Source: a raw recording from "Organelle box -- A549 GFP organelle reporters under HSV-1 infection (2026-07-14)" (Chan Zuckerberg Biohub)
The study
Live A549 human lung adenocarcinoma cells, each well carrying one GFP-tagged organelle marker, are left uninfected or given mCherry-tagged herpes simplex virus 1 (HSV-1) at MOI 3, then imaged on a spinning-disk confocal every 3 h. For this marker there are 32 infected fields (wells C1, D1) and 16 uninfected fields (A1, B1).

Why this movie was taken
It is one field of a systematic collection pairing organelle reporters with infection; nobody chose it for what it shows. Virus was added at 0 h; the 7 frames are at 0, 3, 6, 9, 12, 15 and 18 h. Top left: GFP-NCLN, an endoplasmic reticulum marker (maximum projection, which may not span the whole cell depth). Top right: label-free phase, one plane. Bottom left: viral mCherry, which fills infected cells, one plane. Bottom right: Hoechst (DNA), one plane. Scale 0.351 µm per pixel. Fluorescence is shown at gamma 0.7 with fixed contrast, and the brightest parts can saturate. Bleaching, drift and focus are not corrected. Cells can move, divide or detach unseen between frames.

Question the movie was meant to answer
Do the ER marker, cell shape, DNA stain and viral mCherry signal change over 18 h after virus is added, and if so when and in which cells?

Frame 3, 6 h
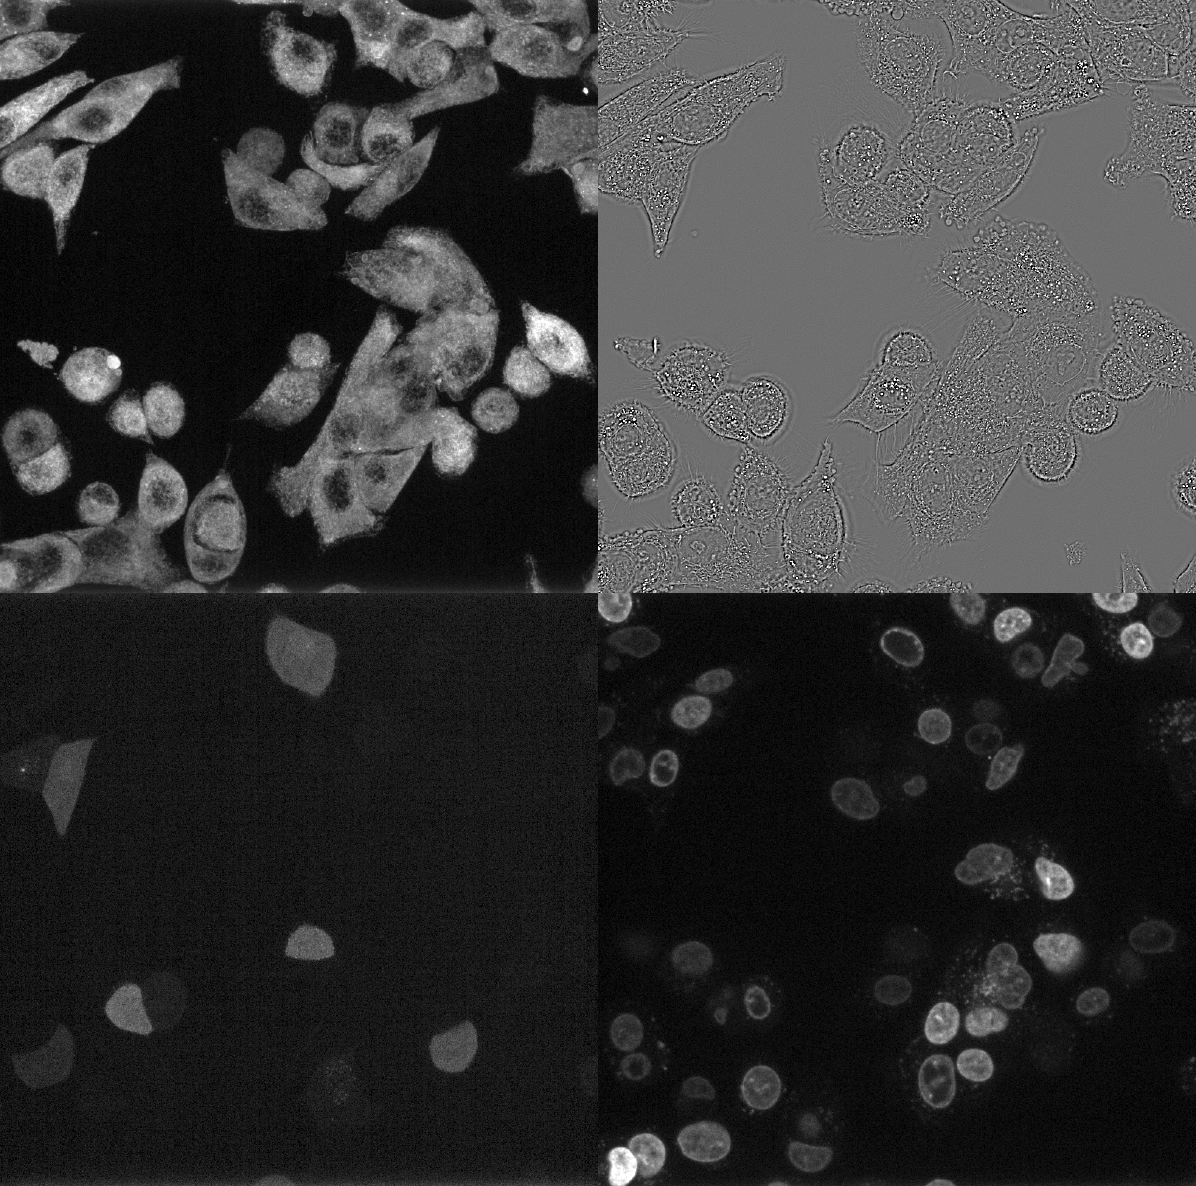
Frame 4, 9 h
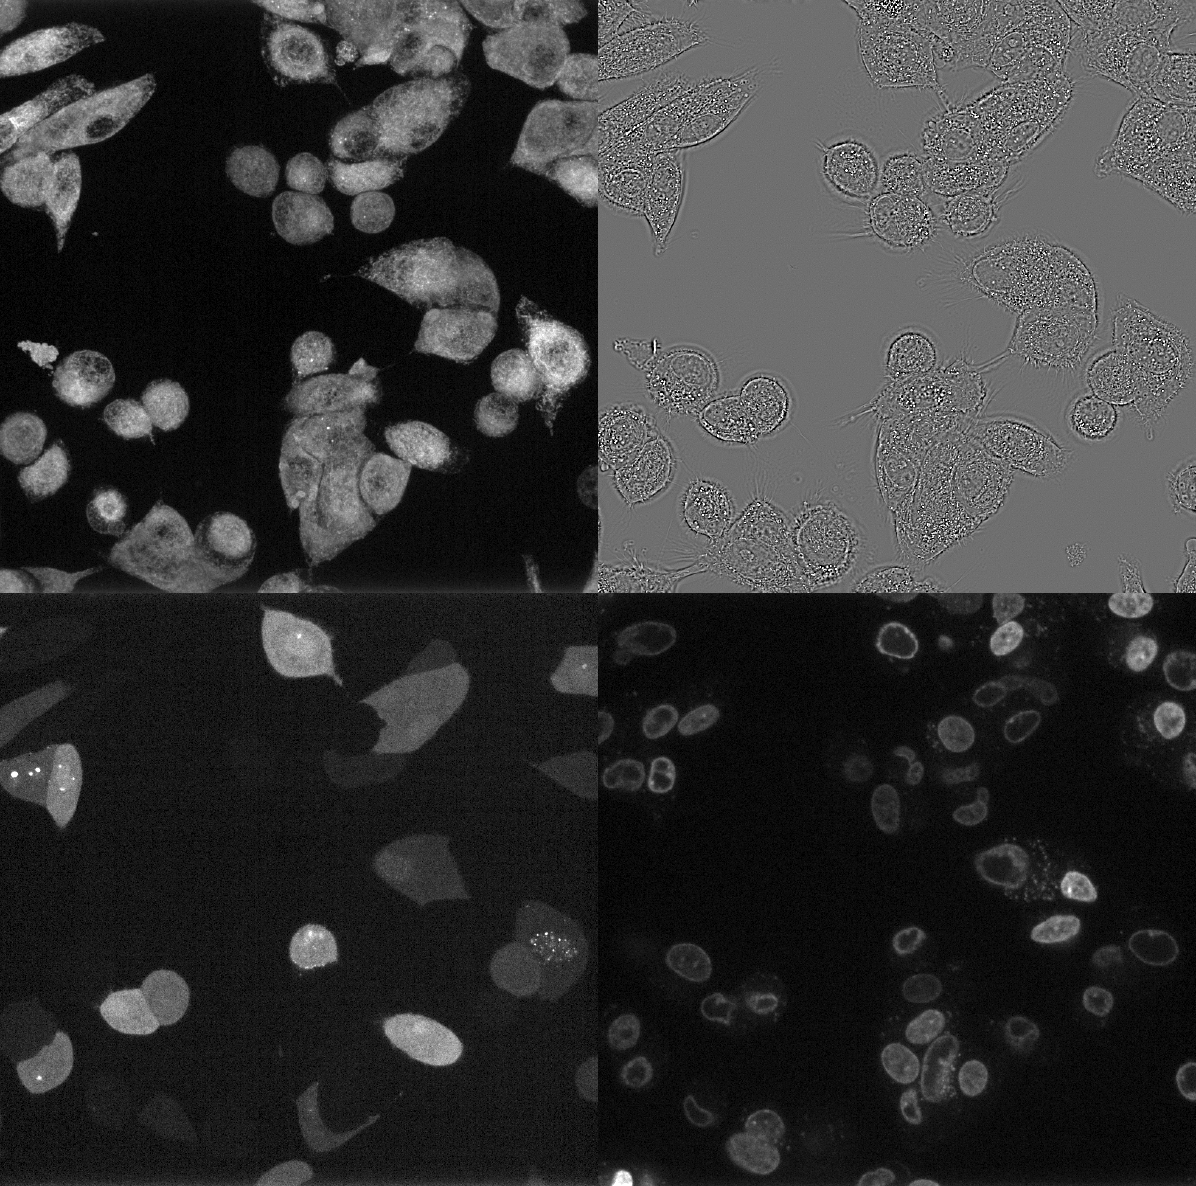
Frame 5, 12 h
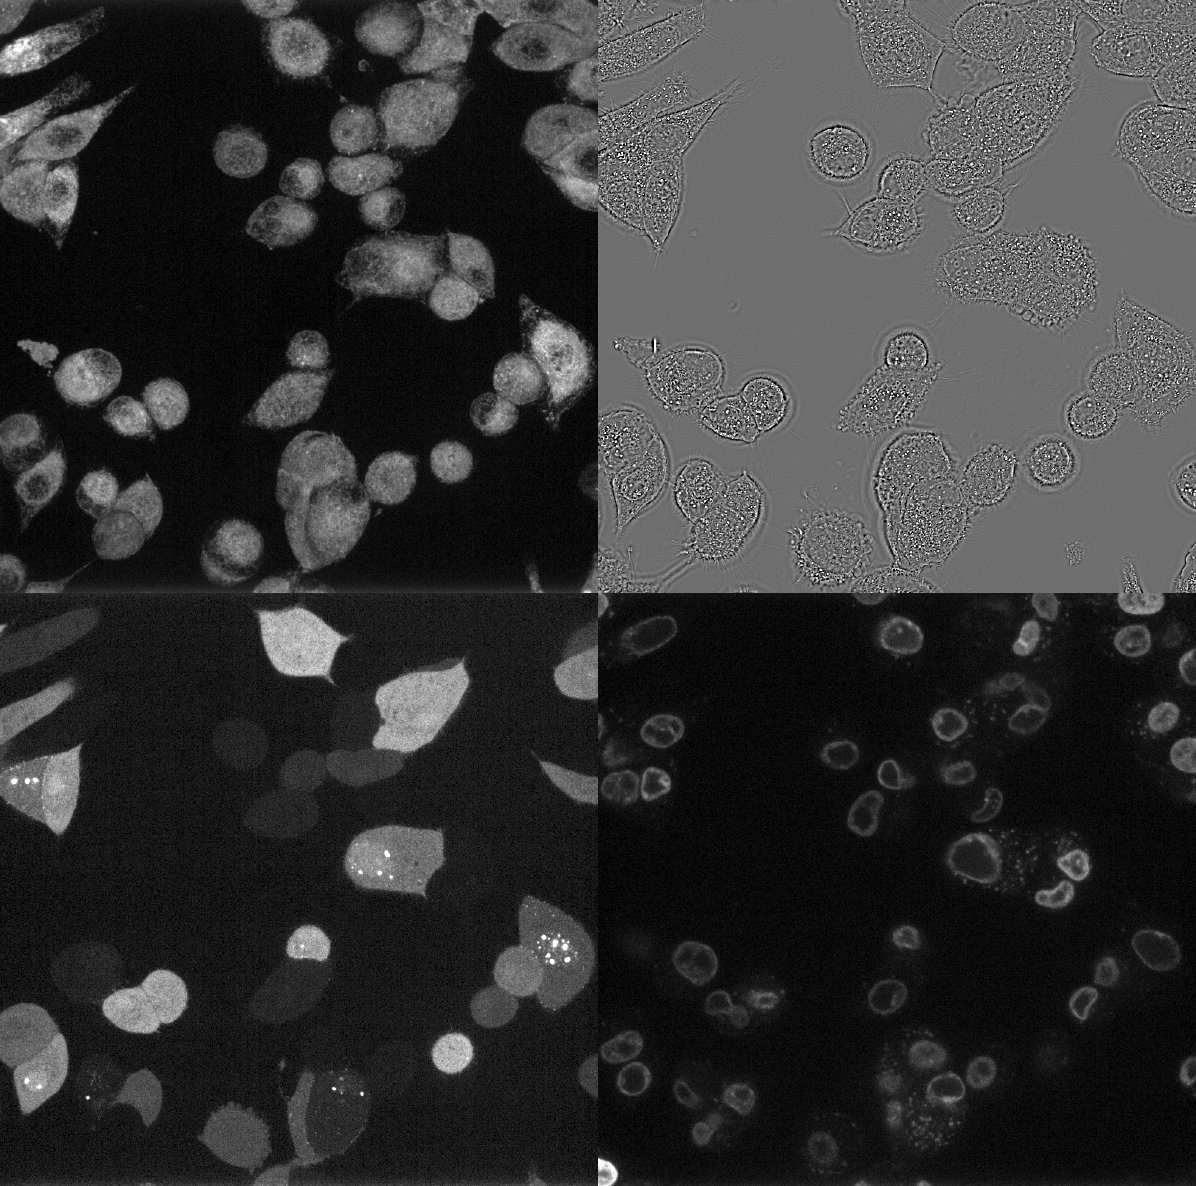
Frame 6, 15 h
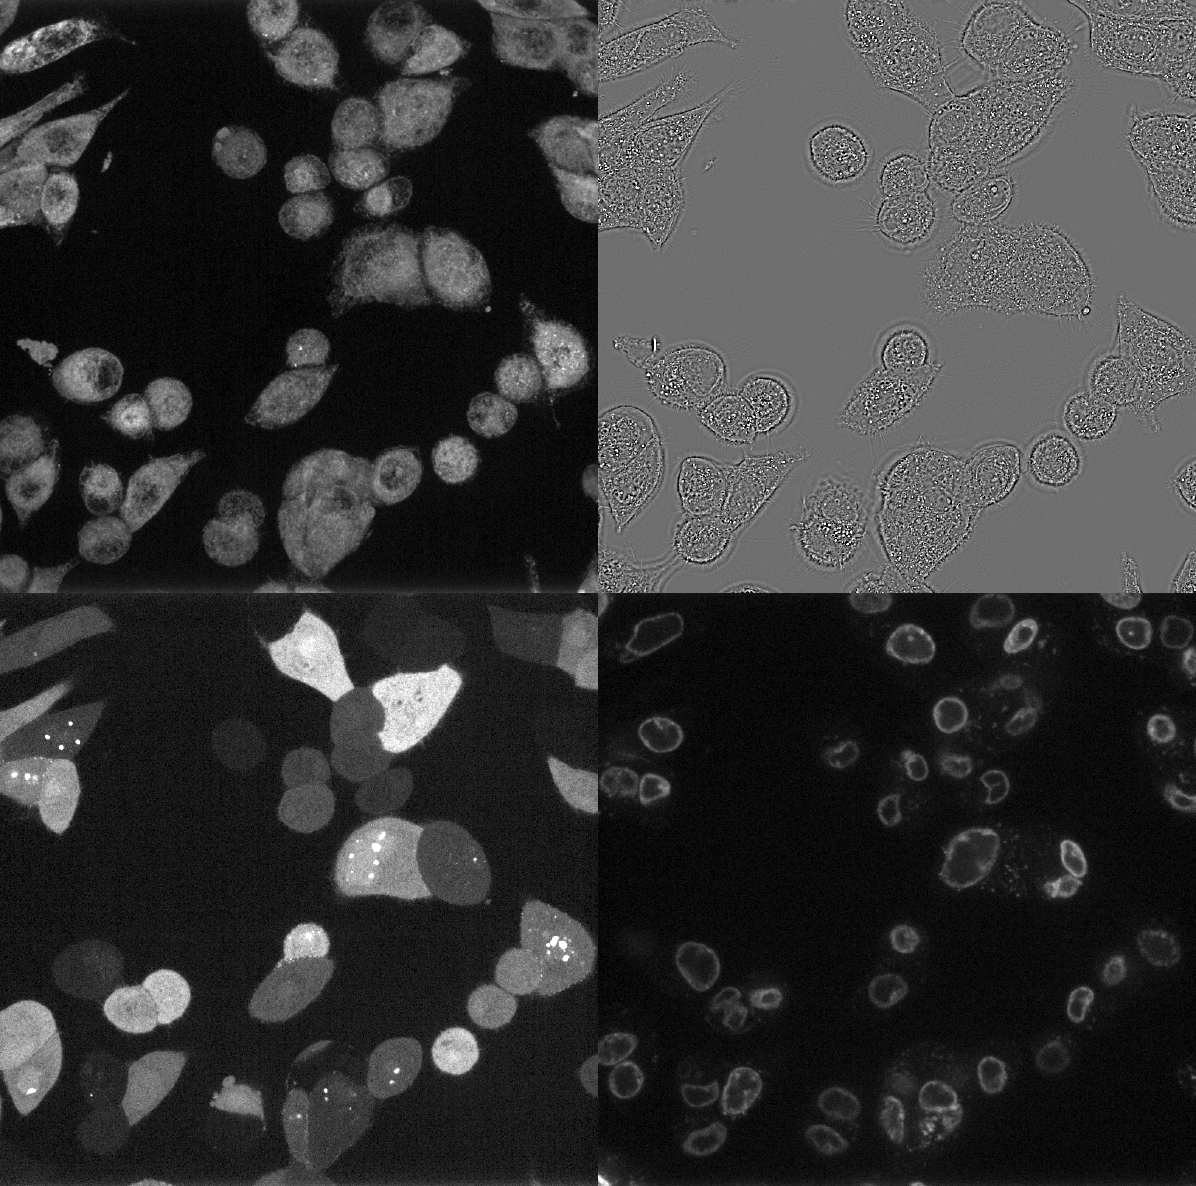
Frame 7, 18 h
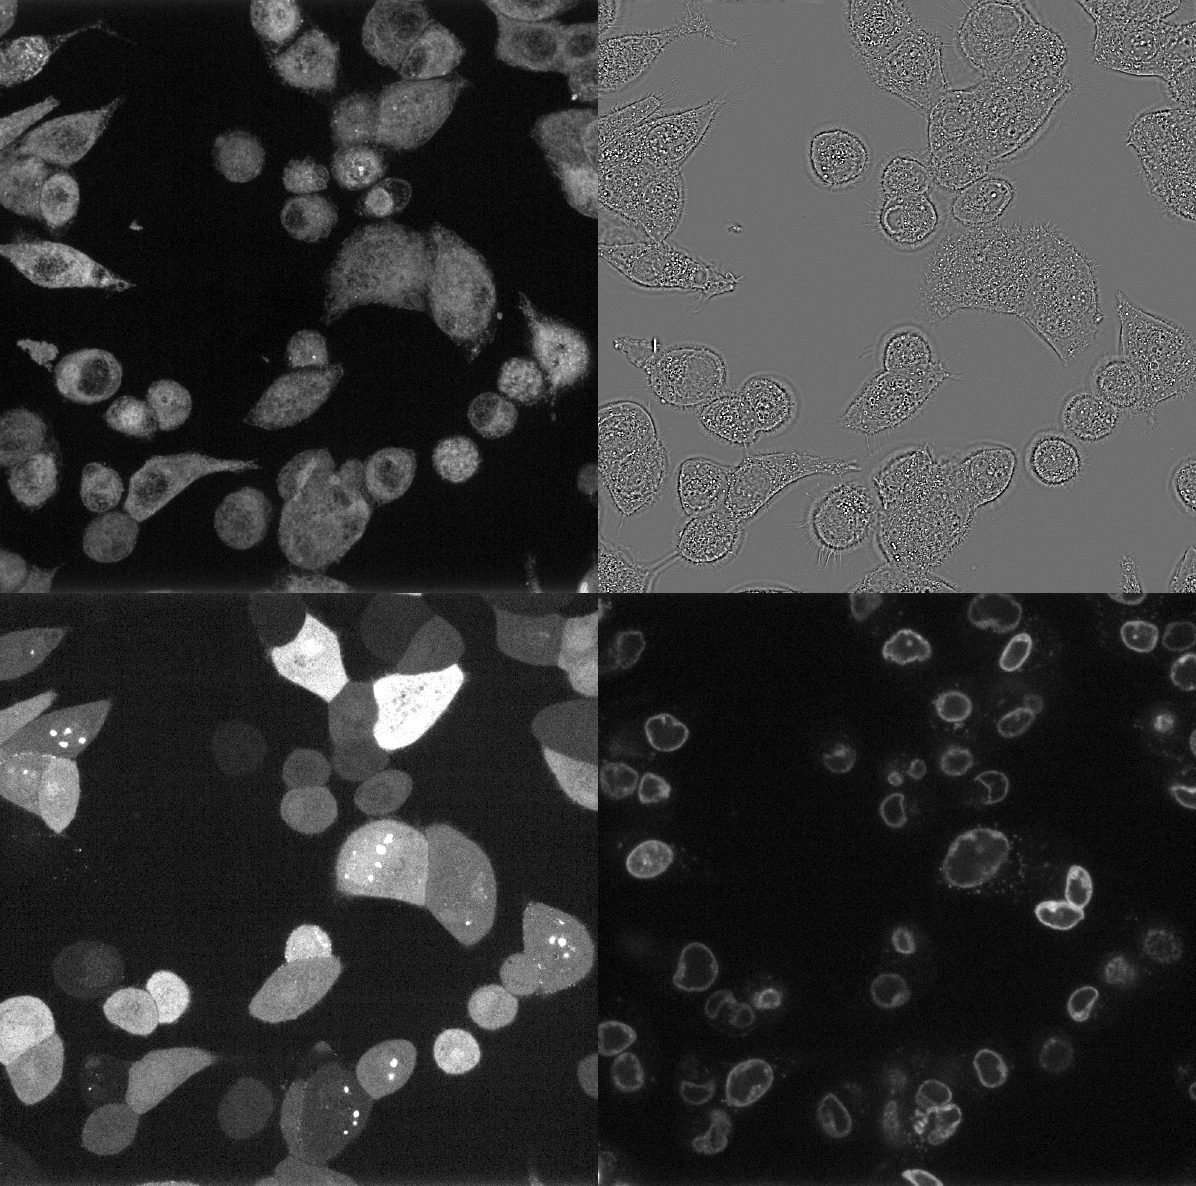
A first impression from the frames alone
Large nuclear mCherry foci form in weak or moderate cells, while the two brightest cells stay mostly diffuse. Seen: a left-hand cell gains about four compact bodies at 15 h with modest total signal, and foci persist there and in the central cell. The two brightest upper cells are mainly diffuse at 15-18 h, although one had a focus at 9 h. The background says only that mCherry fills cells, so the foci are unexplained. Inference: foci could mark replication compartments, capsid assembly sites or aggregates, and two expression states may exist. Saturation and the single plane could hide foci in the brightest cells.

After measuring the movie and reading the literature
Herpesvirus red protein clumps in some nuclei
In about a quarter of herpesvirus-infected cells (29 of 122 nuclei at the last time point of four fields) the virus's red label gathers into bright nuclear spots, probably clumps of viral shell protein, and the idea that the brightest cells lack spots cannot be confirmed because spots there would be hidden.

HSV-1 builds its capsids in the nucleus, so a viral label collecting there is expected if it rides on a capsid protein and surprising if it is free mCherry. The record says only that mCherry fills infected cells.

First, what cannot be kept. The two brightest upper cells look diffuse at 15-18 h, but spots planted in their nuclei were almost never recovered there (0-6 of 40), because diffuse signal, noise and the display ceiling hide them. At 12 h strong planted spots are recovered 40/40 and neither cell has one; weaker spots could still be missed, and only one plane was imaged. One of the two had a focus at 9 h. Across four infected fields, foci were found in 8/34 dim, 15/46 medium and 6/42 bright nuclei (p=0.12), and one frame earlier in 7/48, 10/33 and 4/26 (p=0.78). Bright cells with five or six foci exist. Two expression states are not shown.

What stands is the foci themselves. At the last frame 29/122 mCherry-positive nuclei carry them, in 4 of 4 infected fields, against 0 of 615 uninfected nuclei and 0 of 176 at 0 h. In the main movie they rise from 1/7 at 6 h to 10/37 at 18 h. In the cells examined closely they lie inside the Hoechst rim. Over all frames 131/175 strong spots were nuclear, where area alone predicts about a third. That result rests on well C1 (68/82, 43/50); D1_4 is weak (10/17) and D1_1 shows none (10/26). GFP and Hoechst are not consistently raised at the spots, so bleed-through is unlikely. The mCherry image is a single plane, so projection cannot create the foci; gamma, clipping and a shifting plane can alter their apparent size and number. In one right-hand cell many small puncta precede fewer, larger bodies; merging is inferred from frames 3 h apart.

The cause is untested. Aggregation of a capsid-protein fusion, probably VP26, fits best: the nearest paper opened, PMC3432071, describes single, grainy and aggregated nuclei for fluorescent VP26 viruses, and a review treats such 'assemblons' as dead-end aggregates (PMC4664988). Against it, every positive cell is also filled with diffuse mCherry, edge puncta were not significantly commoner in focus-bearing cells (p=0.09), and chromatin margination did not separate the groups consistently. A mixed stock or dual reporter is the main rival.

The archive's virus record, naming the fusion, would settle most of this; unsaturated z-stacks and a VP5 stain would settle the rest. The phenomenon is known; what remains is a caution that mCherry here mixes diffuse and aggregated signal and clips in bright cells.

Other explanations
1) Mixed virus stock or dual reporter (free mCherry plus a fusion), about 25%. For: dim cells can hold strong foci and diffuse fill is universal. Against: nothing in the record; no genotype data; untested.
2) Aggregation of free mCherry or of another tagged viral protein, about 12%. For: the record says the signal fills cells. Against: foci already form in cells with weak total signal. No virus-free mCherry control exists here.
3) Replication compartments filled with mCherry, about 8%. Against: foci are much smaller than the Hoechst-cleared nuclear interior in the cells zoomed; broad bright nuclear patches in diffuse cells may be these.
4) Optical artefact, bleed-through or debris, about 3-5% for the foci as a whole; likelier for individual cytoplasmic spots.
For 'bright cells stay diffuse': loss of detectability is sufficient at 15-18 h; a real absence remains possible at 12 h for strong spots in the single plane, in 2 of 2 cells.

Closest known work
Nearest: PMC3432071 (opened): HSV-1 with fluorescent VP26; nuclei classed none, single, grainy, aggregate; aggregates depend on tag, cell type and time, contain capsid proteins and often lack capsids; mRFP-VP26 forms fewer. Same: small nuclear puncta and large compact bodies, in a fraction of cells, rising with time. Differs: Vero cells, fixed, known fusion; here A549, live, unknown tag, strong whole-cell diffuse signal. What is left as new: only that such foci occur in this A549 dataset beside a diffuse fill.
PMC4664988 (opened): review; FP-VP26 assemblons are dead-end aggregates linked to dimerization and expression.
PMC5977239 (opened): HSV-2 VP26-mNeonGreen, no aggregates; notes that earlier fusions aggregated and some reverted to non-fluorescent virus.
PMC2913958 (opened): GFP-UL35 virus, punctate spots.
PMC7948757 (opened), PMC12716837 (opened): eYFP-VP26 capsids; not this question.
PMC8123221, PMC6570482 (not opened; abstracts only): ICP4 liquid-like compartments; single-cell heterogeneity.

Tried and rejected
A detector whose threshold scaled with brightness gave 2/42 in the top terciles; rejected as biased against bright cells. Absolute threshold counts broad bright patches as spots; its transplant test recovered 222/270, but it is lenient. Local contrast is the fairest for dim and medium nuclei and fails in the brightest. Nuclear size and Hoechst margination did not separate focus-bearing from focus-free nuclei consistently. Loose spot threshold 149/296 nuclear, replaced by the stricter 131/175. A check printed no text (picture only); a check failed on syntax.

